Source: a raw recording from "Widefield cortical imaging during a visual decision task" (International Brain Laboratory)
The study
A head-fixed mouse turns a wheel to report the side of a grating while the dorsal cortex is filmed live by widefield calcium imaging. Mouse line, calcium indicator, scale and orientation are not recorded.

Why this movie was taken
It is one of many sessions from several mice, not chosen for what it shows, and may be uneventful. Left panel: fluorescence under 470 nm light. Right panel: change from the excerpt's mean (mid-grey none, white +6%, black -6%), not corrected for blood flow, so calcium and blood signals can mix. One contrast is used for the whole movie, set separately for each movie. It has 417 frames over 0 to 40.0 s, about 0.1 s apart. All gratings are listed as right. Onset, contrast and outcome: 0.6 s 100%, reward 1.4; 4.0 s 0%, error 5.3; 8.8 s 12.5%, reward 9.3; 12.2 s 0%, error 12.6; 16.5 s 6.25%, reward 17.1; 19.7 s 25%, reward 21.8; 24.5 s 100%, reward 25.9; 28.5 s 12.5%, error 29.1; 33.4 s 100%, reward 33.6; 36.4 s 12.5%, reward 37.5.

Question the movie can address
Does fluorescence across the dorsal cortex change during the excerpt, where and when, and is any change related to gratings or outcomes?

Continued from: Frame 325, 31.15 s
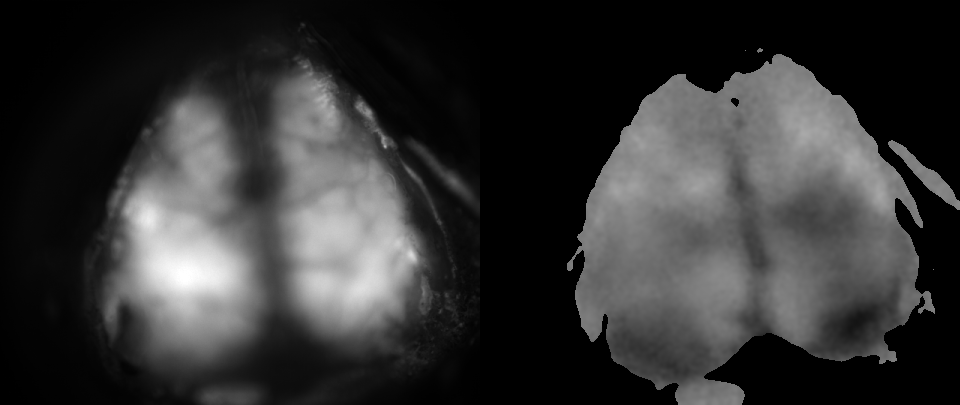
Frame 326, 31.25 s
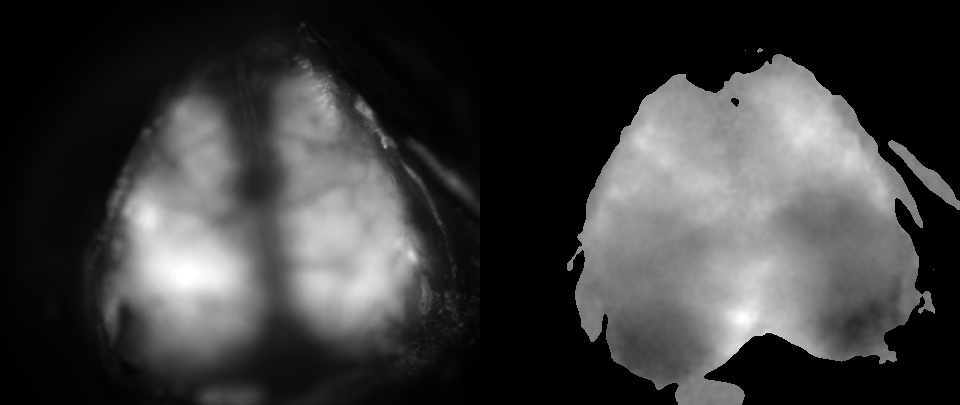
Frontolateral cortex, probably motor and orofacial or forelimb areas, becomes more active on both sides, continuing the rise already under way at 31.15 s. Its foci are strongest in the hemisphere with the deeper posterior dip, and lie well away from the midline, so calcium entry as movement resumes is plausible. The paired sensorimotor lows largely fill in, still lagging on that same side.

How much of this step is neural is uncertain, because the dark midline disappears within 0.1 s and a spot beside the posterior sinus becomes the brightest point. Ordinary changes in blood volume should not be that fast, so displacement of the sinus and meninges fits better. The posterolateral dips, probably visual cortex, stay low on both sides, including near the dim posterior margin. Their persistence through the step supports a real regional change.

This flare falls between trials, about 2.1 s after the error and before the next grating, so a grating or choice is not required, and movement between trials could produce it.

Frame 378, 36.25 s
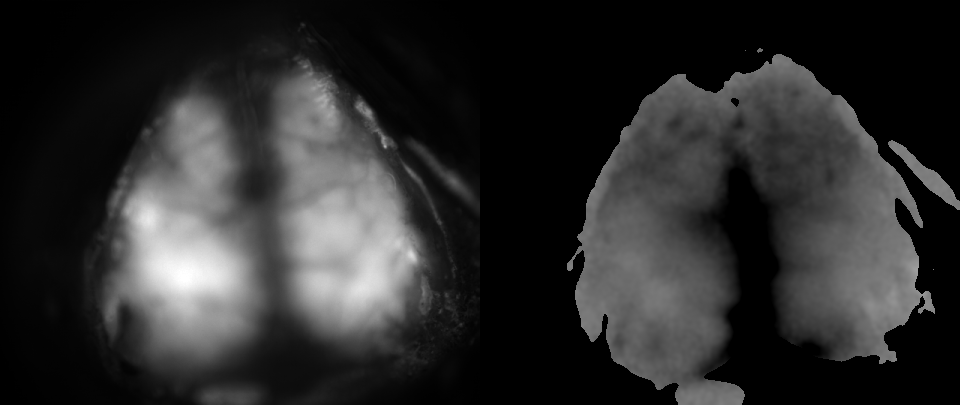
Sensorimotor cortex again becomes active on both sides after a reward, then falls quiet before the next trial. The posterolateral dips deepen once more on one side near 31.5 s and have largely recovered by 32.12 s; a posterior focus then appears on that side at 32.3 s, with no grating on the screen. Frontal cortex is low at 32.88 s, before the 100% grating. At 33.75 s, 0.35 s after onset and just after reward, a midline flare obscures any modest response, and no clear one-sided visual response stands out. At 34.2 to 34.3 s the midline is back at or below average, yet strong paired patches, above 5%, persist and last to 34.62 s, so calcium during licking or limb movement is likely.

At 35.38 s these areas are deeply low, probably from reduced movement with delayed blood absorption adding. Posterolateral cortex also dips, somewhat more in one hemisphere, about 1.7 s after reward. Because no error came before it, an error is not required for such a dip, and a general shift in arousal or blood flow remains possible.

By 36.25 s the posterior dips have eased, but frontal cortex remains low. The midline stays dark for more than a second, long enough for veins refilled with blood in a still animal, or for tissue settled at a different depth; it exaggerates the medial loss.

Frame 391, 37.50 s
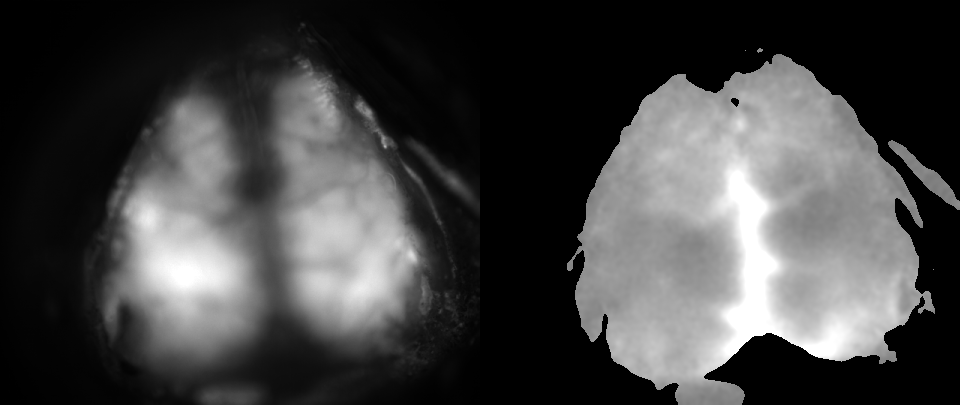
Posterior cortex, probably a visual area, becomes more active in one hemisphere late in the 12.5% trial. A compact focus near its posterior margin is clear by 37.12 s, about 0.7 s after grating onset, and stronger at 37.31 s, while the other side shows only a broader, weaker rise. The focus emerges while the midline is still dark, so the midline flare cannot explain it. It lies in the hemisphere opposite the focus of the 25% and second 100% trials, although all these gratings are on the right. The two sides cannot both be a crossed response, so arousal, eye movement or grating motion across both visual fields is as plausible as grating onset.

Frontal cortex returns near average by 36.63 s, but the midline trough shrinks with it, so only part of that recovery may be neural. Frontolateral cortex then dims on the side of the posterior focus, unlike a general rise in activity.

At 37.50 s, about at reward, the midline flares and frontal cortex brightens, while paired sensorimotor patches remain comparatively low. Fine vessels branching from the sinus brighten too, which fits reduced absorption in veins or a shift of the tissue during movement and would mask any reward response.

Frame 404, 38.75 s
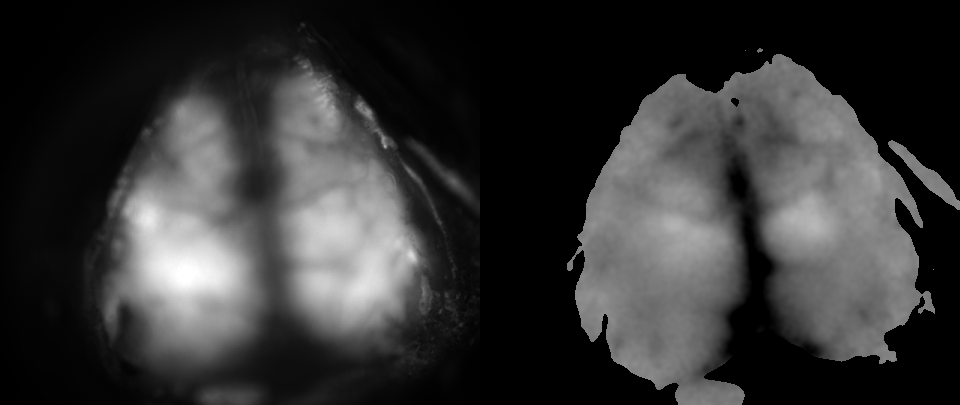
Sensorimotor cortex goes through its clearest post-reward sequence, with activity moving from lateral to medial areas within about 0.9 s. In the hemisphere opposite the posterior focus of this trial, a frontolateral focus, probably forelimb or orofacial cortex, appears by 37.69 s and peaks near 37.88 s, with a weaker counterpart on the other side. It grows as the midline flare disappears, so the flare cannot explain it, and its speed favours calcium over blood. By 38.08 s activity extends medially on both sides, and by 38.37 s paired medial patches, perhaps limb and trunk areas, dominate. Licking or paw movement followed by a postural adjustment could recruit these areas in turn; activity spreading across cortex is an alternative.

The posterior focus has gone by 37.88 s, perhaps as the visual drive ends, though the fading flare contributes.

By 38.75 s the medial patches have weakened but persist beside a deepening midline trough. That trough probably exaggerates the medial frontal loss, although delayed blood absorption could add to it.

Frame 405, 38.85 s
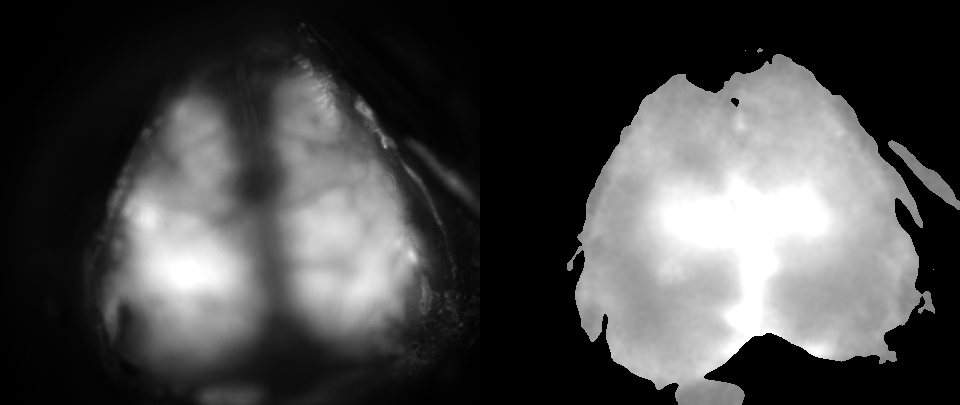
Sensorimotor cortex probably fires strongly on both sides, about 1.35 s after reward, in a second surge rather than the decline I described at 38.75 s. The paired medial patches, perhaps limb and trunk areas, jump from modestly raised to the top of the contrast range within 0.1 s, so their peak size is unknown. Calcium can rise this fast, and a postural or limb movement recruiting both sides would fit, much as at 10.19 s.

The midline reverses from trough to flare in the same step, too fast for an ordinary change in blood volume, so displacement of the sinus and meninges by movement probably inflates the join between the patches and part of the frontal lift. It explains the patches less well: they reach far to the side, away from the sinus, and end up well above frontal cortex. Posterolateral cortex, probably visual, rises less. Whether the patches outlast the flare will decide how much is neural.

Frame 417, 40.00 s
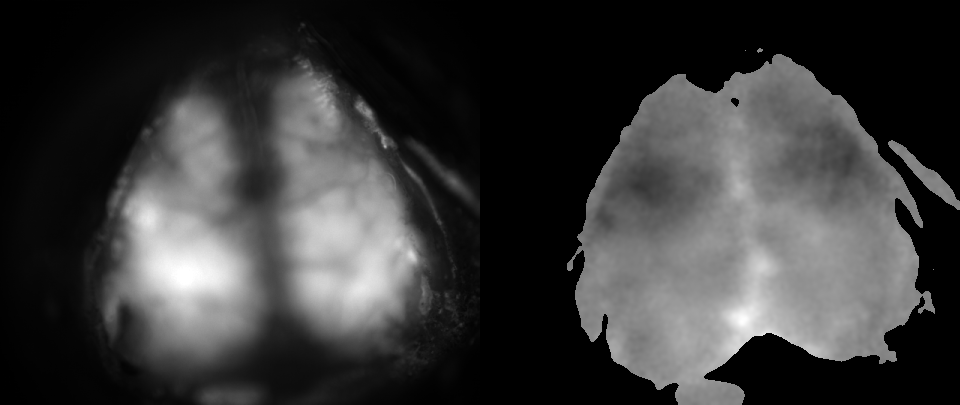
The sensorimotor surge is largely real: the paired medial patches, perhaps limb and trunk areas, widen laterally by 39.04 s as the midline flare shrinks, and stay at or near the top of the contrast range at 39.23 to 39.4 s, after the flare has faded. This settles the doubt at 38.85 s in favour of strong firing on both sides, with the flare accounting mainly for the join between the patches. A postural or limb movement would fit, though no behaviour is visible.

Activity then ends quickly. The patches shrink from about 39.5 s, slightly later in one hemisphere, and have essentially gone by 39.81 s, as firing stops and calcium is cleared. Frontolateral cortex, raised until about 39.4 s, falls to about 3% below average on both sides, while the former patches return only to near average. Reduced movement-related firing probably contributes, with delayed blood absorption possible.

At 40.00 s the midline flares again, yet these lows persist, so they are not the same midline fluctuation.

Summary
The dorsal cortex of an awake mouse reports pooled neuronal calcium through its indicator, mixed here with absorption by blood. Sensorimotor cortex dominated the excerpt, swinging between low and high states, mostly in both hemispheres together. It lay 2.5 to 5% below average in the second before nine of the ten gratings (not before 16.5 s), and also between trials at 30.5–30.8 s. It rose after all seven rewards, peaking 0.3–1.9 s later at 3.6% or more above average and often at the contrast limit; after the three errors it peaked at about -0.7, 2.6 and 1.4%. Firing linked to licking or limb movement probably drove the rises, and quieter behaviour with delayed blood absorption the lows, but no behaviour was visible. Posterolateral cortex, probably visual, dipped by 4–5% on both sides near 7.1, 14.4, 31.0–31.5 and 35.3 s. A posterior focus rose mainly in one hemisphere at 21.0–21.9, 24.9–25.4, about 27.2 and 32.3 s, and mainly in the other near 16.5 and 37.1–37.6 s. The midline flared within 0.3 s of all ten outcomes, often starting earlier, and sometimes between trials. Over the sinus the absolute gain exceeded that of the brighter cortex beside it, so uniform added light does not explain it. Movement that displaces the meninges (PMC10942541) or empties midline veins (PMC11931294) could, and long dark periods between trials may be the reverse.

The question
The movie answers this partly. Fluorescence clearly changes, most strongly in paired sensorimotor areas and to a lesser extent in posterior cortex. The best outcome-related pattern is the larger sensorimotor rise after reward than after error; three other sessions of this mouse show the same difference. The rise often begins before the outcome (9.04, 20.6 and 25.6 s), so movement for the choice probably starts it and licking may prolong it. All three errors, but only one of seven rewards (33.6 s), are followed by a deep posterior dip 1.6–2.0 s later. The numbers are small and the other sessions separate the outcomes only weakly, so a link with errors is possible, not shown. A reproducible grating response is not demonstrated: the posterior focus appears late in some trials, begins before the grating at 16.5 s, appears with no grating at 32.3 s, is absent after other strong gratings, and changes hemisphere although every grating is on the right. Which hemisphere is left is unknown, and side cannot be compared.

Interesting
1. After the last reward, activity passes from a frontolateral focus (37.69–37.88 s) to paired medial patches (38.37 s), which surge until about 39.4 s; the reward at 9.3 s is followed by a similar order (9.6–9.7, then 10.4–10.8 s). Successive body movements, or spread across cortex, could produce this. I am fairly sure of the order, not the cause. Video of face and paws aligned to many rewards, then silencing the frontolateral area, would separate these.

2. Posterolateral cortex dips while frontolateral cortex rises (31.25 s), more deeply in one hemisphere. This may mark an arousal or eye-movement change, or blood absorption. I am confident of the opposition, unsure of its origin. Pupil tracking and 405 nm blood correction would test it.

3. The posterior focus switches hemisphere between trials with the same grating side, so it may follow eye position, arousal or grating motion more than onset. I am confident of the switch, not of its meaning. Eye tracking, passive gratings on either side, still or moving, and mapped visual areas with known orientation would test this.

